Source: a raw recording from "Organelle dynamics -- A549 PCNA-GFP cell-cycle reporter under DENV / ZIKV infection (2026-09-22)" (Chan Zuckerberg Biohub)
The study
Live A549 human lung adenocarcinoma cells, endogenously tagged with PCNA-GFP, were left uninfected (well C2) or infected with Dengue (C3) or Zika virus (C4) at MOI 5, 70,000 cells seeded per well, and imaged on the mantis label-free and light-sheet microscope. There are 28 fields per condition.

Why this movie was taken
It is one Dengue field from a collection made to follow a cell-cycle marker and cell structure during infection; it was not chosen for what it shows. Left panel: PCNA-GFP (white), a reporter of DNA replication foci in S phase. Right panel: label-free phase of the same field, one plane. No channel reports which cells are infected. 91 frames, 30 min apart, from 3 h to 48 h after infection; 0.227 µm per pixel. Fluorescence is a projection that may not span the cells' whole depth, reduced in size, at fixed contrast with gamma 0.55; the brightest parts can saturate. Bleaching, drift and focus are uncorrected. Fields of one well can overlap, so they are not independent replicates. The virtual-stain channels are not shown.

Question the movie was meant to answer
After exposure to Dengue virus, do the PCNA signal, cell division, and the cells' number and shape change over time, and if so when and in which cells?

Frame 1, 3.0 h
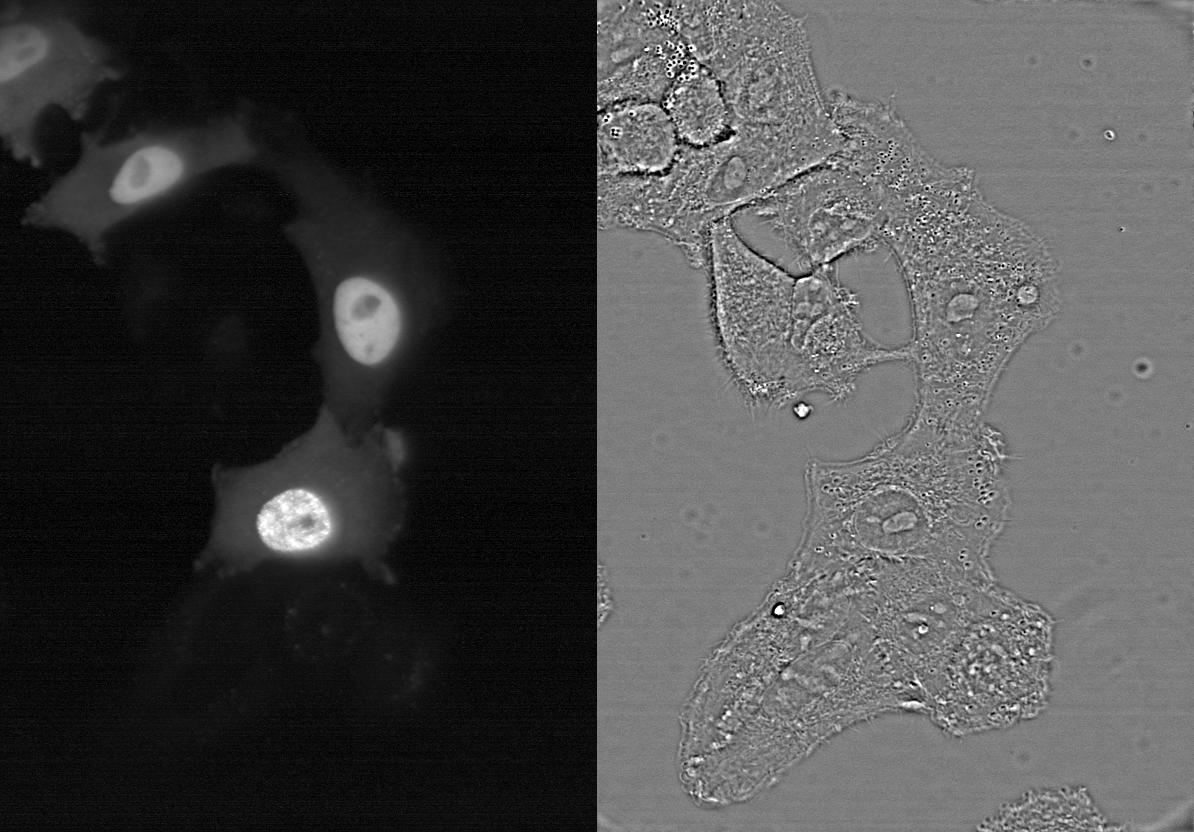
These A549 lung epithelial cells carry GFP on their own PCNA, the sliding clamp that holds DNA polymerases on the template. In G1 and G2, PCNA is mostly diffuse in the nucleus. In S phase, clamps load at active forks and gather into foci whose pattern shifts as replication moves from early- to late-replicating chromatin. At mitosis the nuclear envelope opens and PCNA spreads through the cell. Dengue, an RNA virus, replicates on remodelled ER membranes in the cytoplasm, so any effect on this cycle would probably be indirect, through stress, innate signalling or cell death.

At 3 h the cells form a sparse, spread and attached island with thin lamellar edges, and they are not synchronised. One cell is replicating its DNA: its nucleus is packed with bright foci outside the nucleolus, probably early to mid S phase. Its tagged neighbours hold smooth nuclear PCNA that leaves the nucleoli dark, so they are in G1 or G2, which this pattern cannot separate. Several other cells, including the central pair and those at the lower end, have almost no signal, probably because they lack or barely express the tag; their cycle must be judged from shape. Two compact, rounded cells lie in the upper cluster, without clear mitotic chromosomes. Nothing yet identifies an infected cell, and this early state serves as the baseline.

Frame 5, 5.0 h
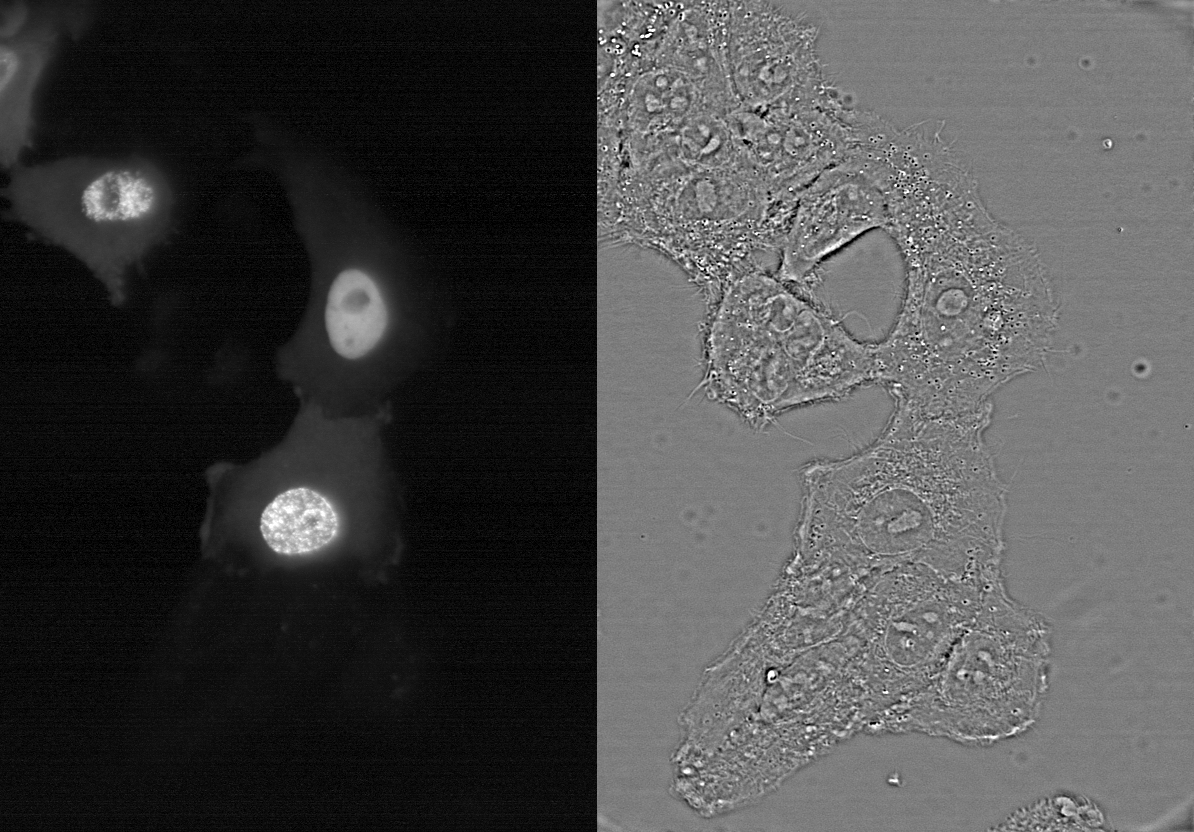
The tagged cell at the edge of the upper cluster enters S phase. Its nuclear PCNA is smooth at 3 h, faintly granular by 3.5 h and gathered into sharp foci around a dark nucleolus by 4 h, as expected when licensed origins fire and clamps load at new forks. This shows that the cell had been in late G1, so Dengue exposure has not blocked its G1/S transition, though whether it is infected is unknown. The lower replicating cell keeps its foci throughout and so remains in S phase, while the tagged cell between them stays diffuse.

Two weakly tagged cells divide. One of the central pair rounds into a smooth sphere with retraction fibres at 3.5 h while its partner stays flat, and from 4 h three faint PCNA nuclei lie where there had been two. In the upper cluster an ovoid, detached cell at 3.5 h is replaced by two flattened cells whose nucleoli are sharp by 5 h. Anaphase fell between frames in both. The two cells that were already rounded at 3 h flatten among their neighbours, perhaps daughters re-adhering after an earlier division. No cell is clearly dying.

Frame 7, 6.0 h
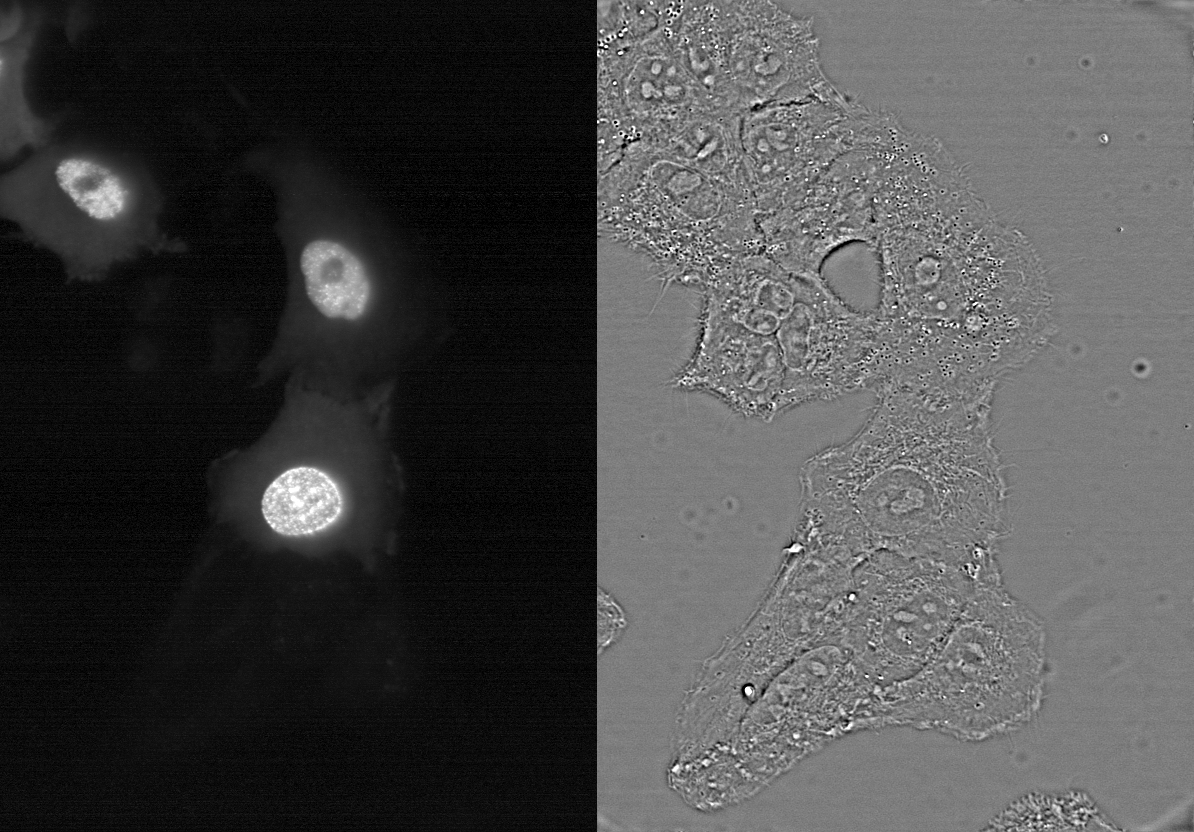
The tagged cell between the other two now begins S phase. Its PCNA is still smooth at 5.5 h but breaks into many fine foci around the dark nucleolus by 6 h, as clamps load at newly fired origins. Its earlier diffuse pattern was therefore late G1, not G2, and this is the second G1/S entry seen here after Dengue exposure, though neither cell is known to be infected.

The lower cell has moved further through its replication programme: PCNA now traces the nuclear rim and gathers in larger patches in the interior, probably around nucleoli. In other mammalian cells this marks mid S phase, when peripheral and perinucleolar heterochromatin is copied. The upper cell still has foci, so it remains in S phase.

The open space between the central cells shrinks as its neighbours spread into it, which suggests active lamellae and healthy adhesion. No cell divides or clearly dies.

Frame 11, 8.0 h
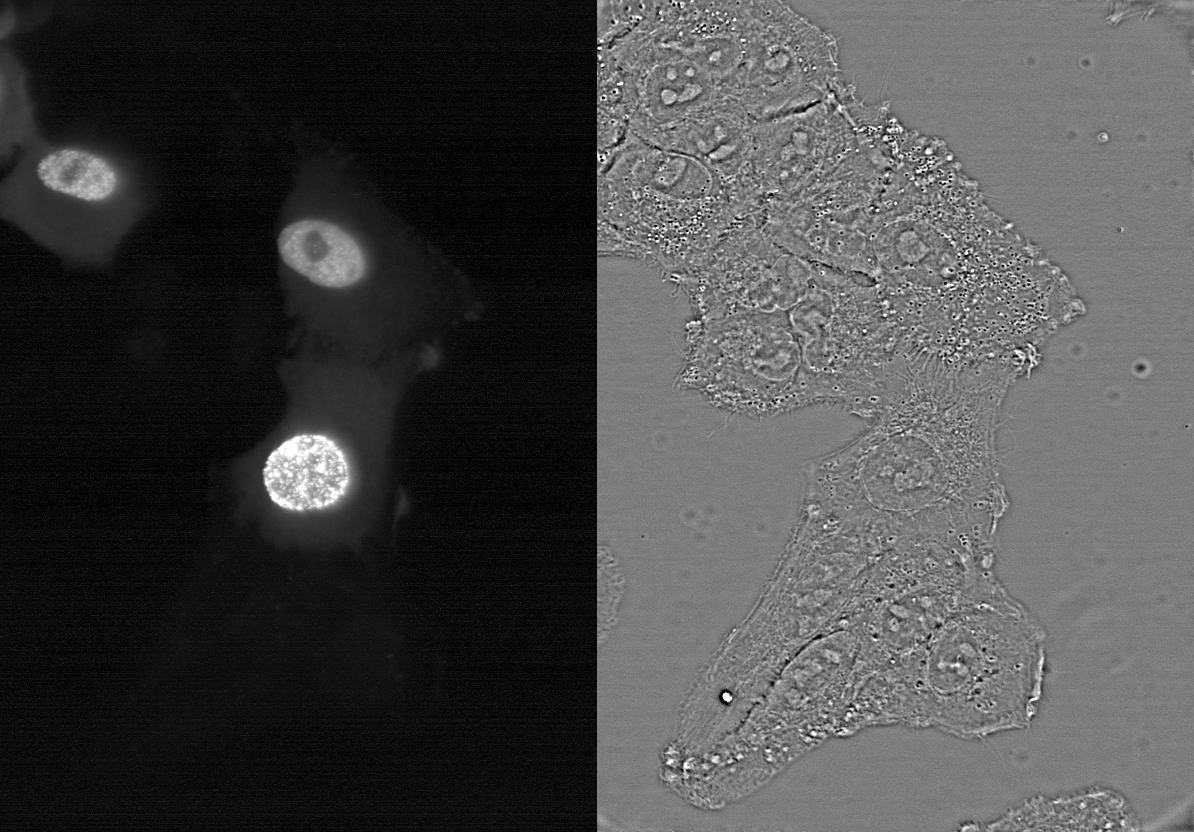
The lower cell is advancing from mid toward late S phase. Its PCNA holds a bright nuclear rim through 7.5 h, then gathers by 8 h into fewer, coarser foci throughout the nucleus, as expected when clamps unload from finished regions and cluster at later-replicating heterochromatin. Its nuclear area grows by almost a fifth in these 2 h, consistent with rising DNA and protein content. This ordered progression argues against a replication arrest in this cell, whose infection status remains unknown.

The upper cell keeps fine foci and stays in S phase. The middle cell does too: its foci stand out at 6.5 h, soften at 7–7.5 h and remain visible at 8 h, always more contrasted than its smooth nucleus before 6 h. Early S phase has many small foci, which a slight focus change could blur, so the dip is not an exit from replication.

Neighbouring cells close the central gap by about 7 h, leaving a narrow seam, while the middle cell pushes a ruffling corner into open space. No cell divides or clearly dies.

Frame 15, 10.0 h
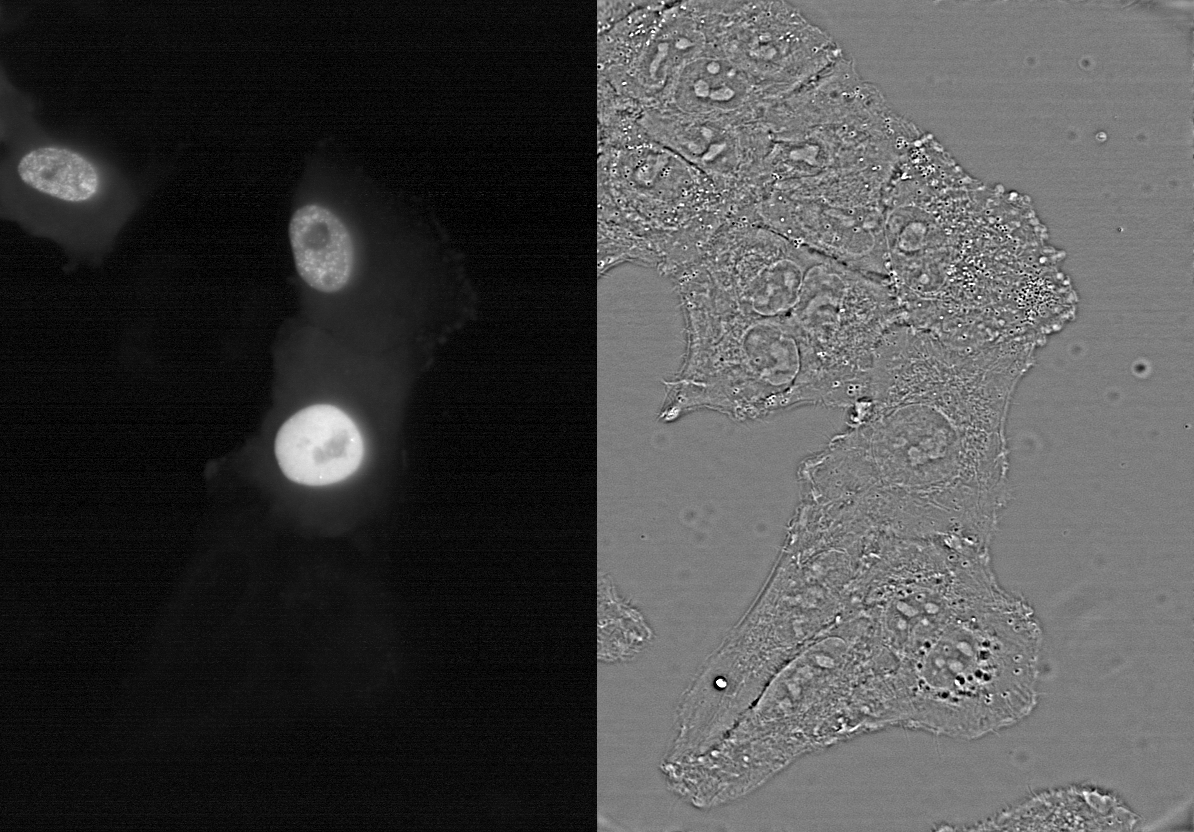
The lower tagged cell finishes replicating its genome and enters G2. Its PCNA gathers into large, bright late-S clusters by 9 h, thins by 9.5 h to scattered foci over a rising diffuse pool, and by 10 h is almost uniform outside a dark nucleolus, with only a few specks left. Clamps are probably unloaded as the last heterochromatic forks terminate, returning PCNA to the soluble pool. Its nucleus is now over 40% larger in area than at 3 h. Having been in S phase since at least 3 h, this cell was not blocked from completing it, whatever its infection status.

The middle cell's fine foci sharpen again from 9 to 10 h. They have persisted since about 6 h without coarsening, so it is still in early S phase. The upper cell stays in S phase.

The weakly tagged cell at the lower outer corner accumulates round perinuclear bodies from 8.5 h. These could be vacuoles from membrane uptake or lipid droplets; nothing ties them specifically to Dengue. No cell divides or clearly dies.

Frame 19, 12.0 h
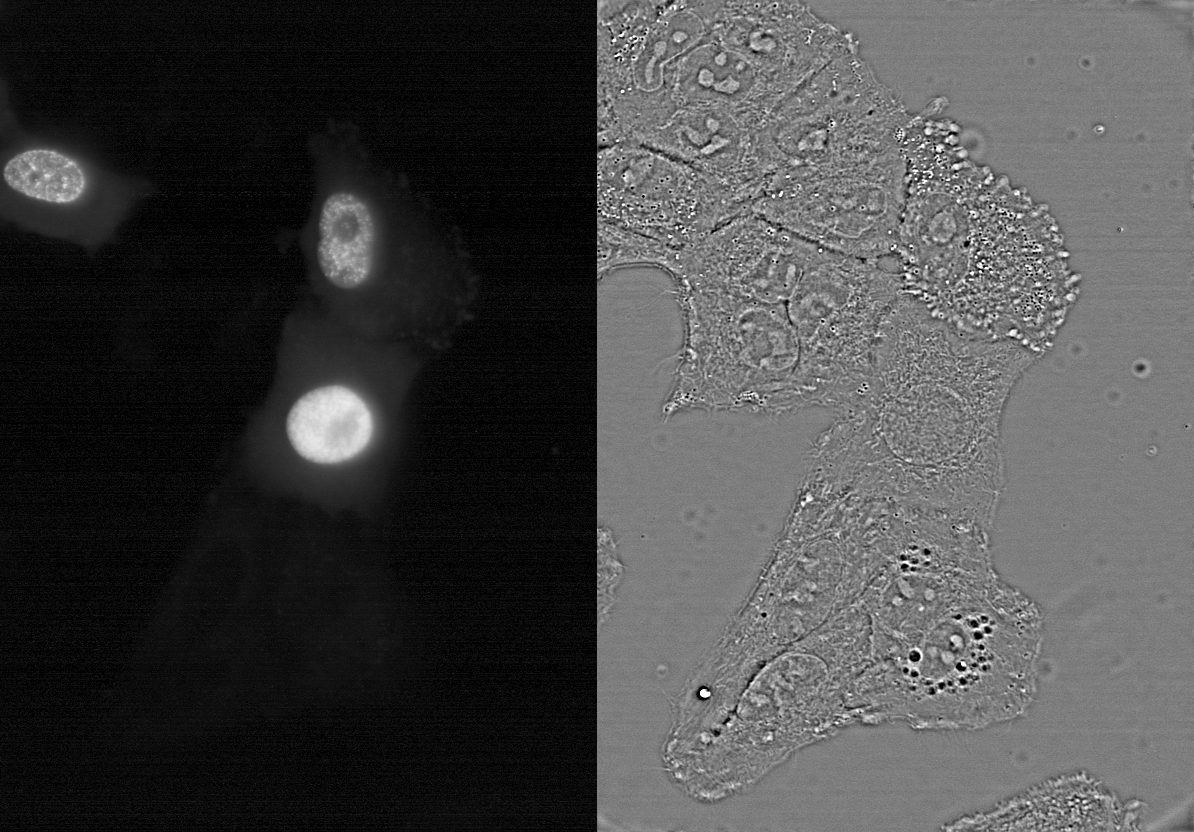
The lower tagged cell is probably going from G2 into prophase. Its last replication specks vanish by 11 h and its nucleoli stay sharp through 11.5 h. At 12 h the nucleolus fades in both PCNA and phase, and nuclear PCNA turns faintly mottled, as expected if nucleoli disassemble while condensing chromatin excludes soluble PCNA. PCNA is still confined to the nucleus, so the envelope is probably intact, and the cell has not rounded. A focus shift could mimic part of this; envelope breakdown would confirm it.

The upper cell moves into mid S phase, its fine foci giving way to a brighter rim and larger interior patches by 12 h, about 8 h after entry. The middle cell keeps replicating, but its body contracts from 11 h and its margin fills with knobs, probably ruffles or blebs. Its foci rule out mitotic rounding; contractility or stress is possible.

In the corner cell, the perinuclear bodies become fewer and larger, suggesting fusion or swelling. No cell divides or clearly dies.

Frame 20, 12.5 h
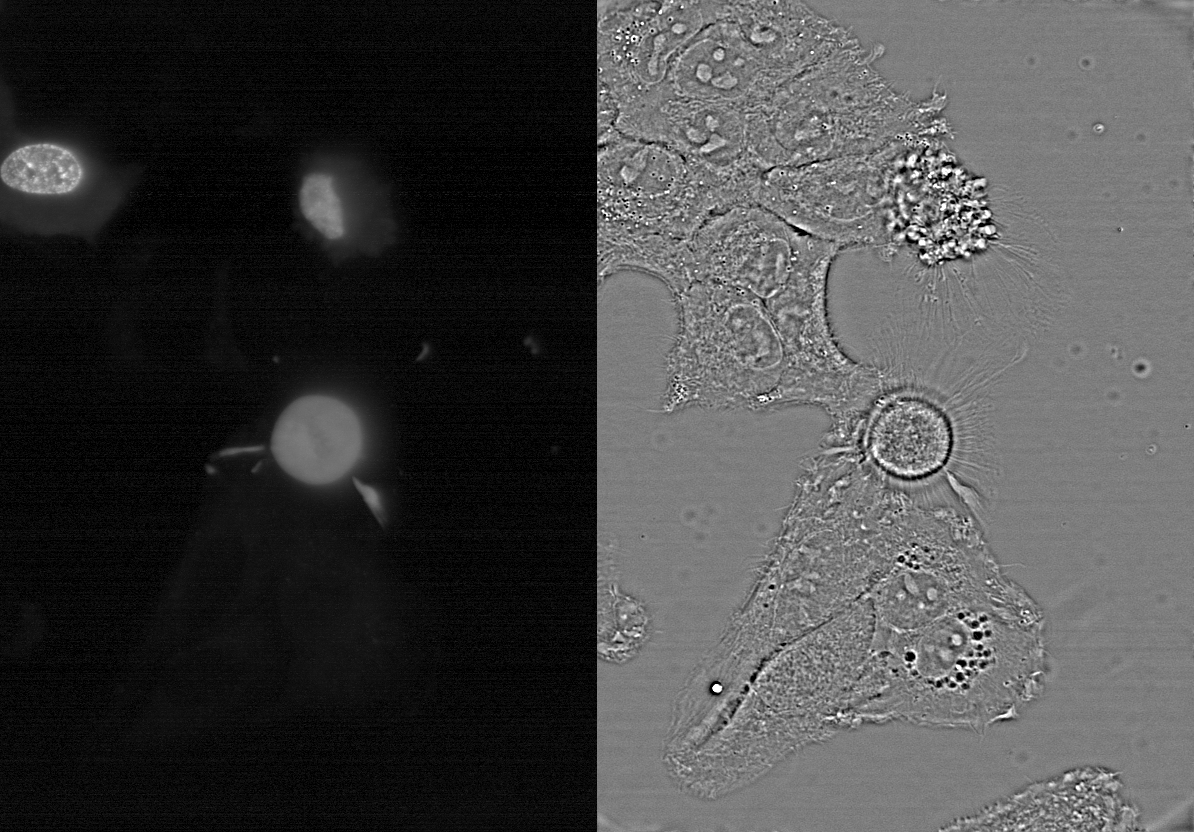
The lower tagged cell enters mitosis, confirming the prophase call. Within 30 min its nuclear envelope opens and PCNA dilutes evenly through the rounded cell, while a faint dark band across the middle is probably chromosomes excluding PCNA as they gather toward a metaphase plate. Cortical tension has pulled the cell into a sphere, leaving retraction fibres and PCNA-filled adhesive strands that can guide respreading. This cell went from S phase through G2 into mitosis after Dengue exposure, infected or not.

The middle cell takes a different course. It collapses into a knobbly, blebbing mass trailing retraction fibres, and its nucleus shrinks, turns angular and loses distinct foci, though PCNA stays nuclear. This is not mitotic rounding; it is probably early apoptosis during S phase, although rounding out of focus could also blur foci. Dengue, replication stress or chance could be responsible. The two retractions open a gap beside the central cells. The upper cell, with its bright rim and patches, continues mid S phase.

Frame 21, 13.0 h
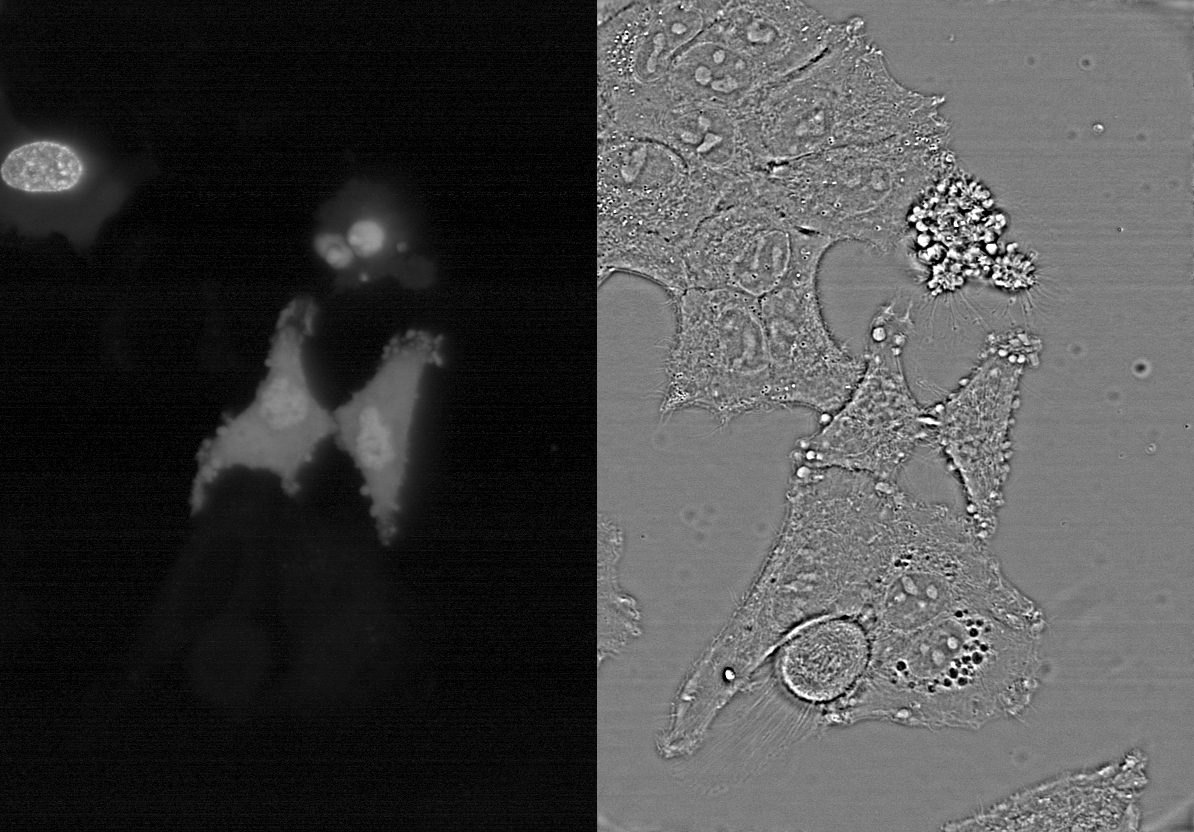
The lower tagged cell has divided, completing S phase, G2 and mitosis after Dengue exposure. Anaphase and furrowing fell between frames. Two daughters now meet at a narrow, phase-bright junction, probably the midbody, so abscission may not be finished. Their nuclei have re-formed and hold PCNA only modestly above the cytoplasm, which suggests that import through the new envelopes is still under way. Both daughters are already spreading into points edged with blebs, apparently guided by the mother's adhesive strands.

The middle cell is dying, supporting the earlier apoptosis call: its nucleus has broken into smooth, rounded PCNA-containing bodies, and its cytoplasm is splitting into blebbed clumps. It had been replicating DNA, but this does not show whether Dengue or replication stress killed it.

In the lower group, a weakly tagged cell rounds into a smooth sphere with retraction fibres, probably entering mitosis, though no chromosome plate is resolved. The upper cell remains in mid S phase.

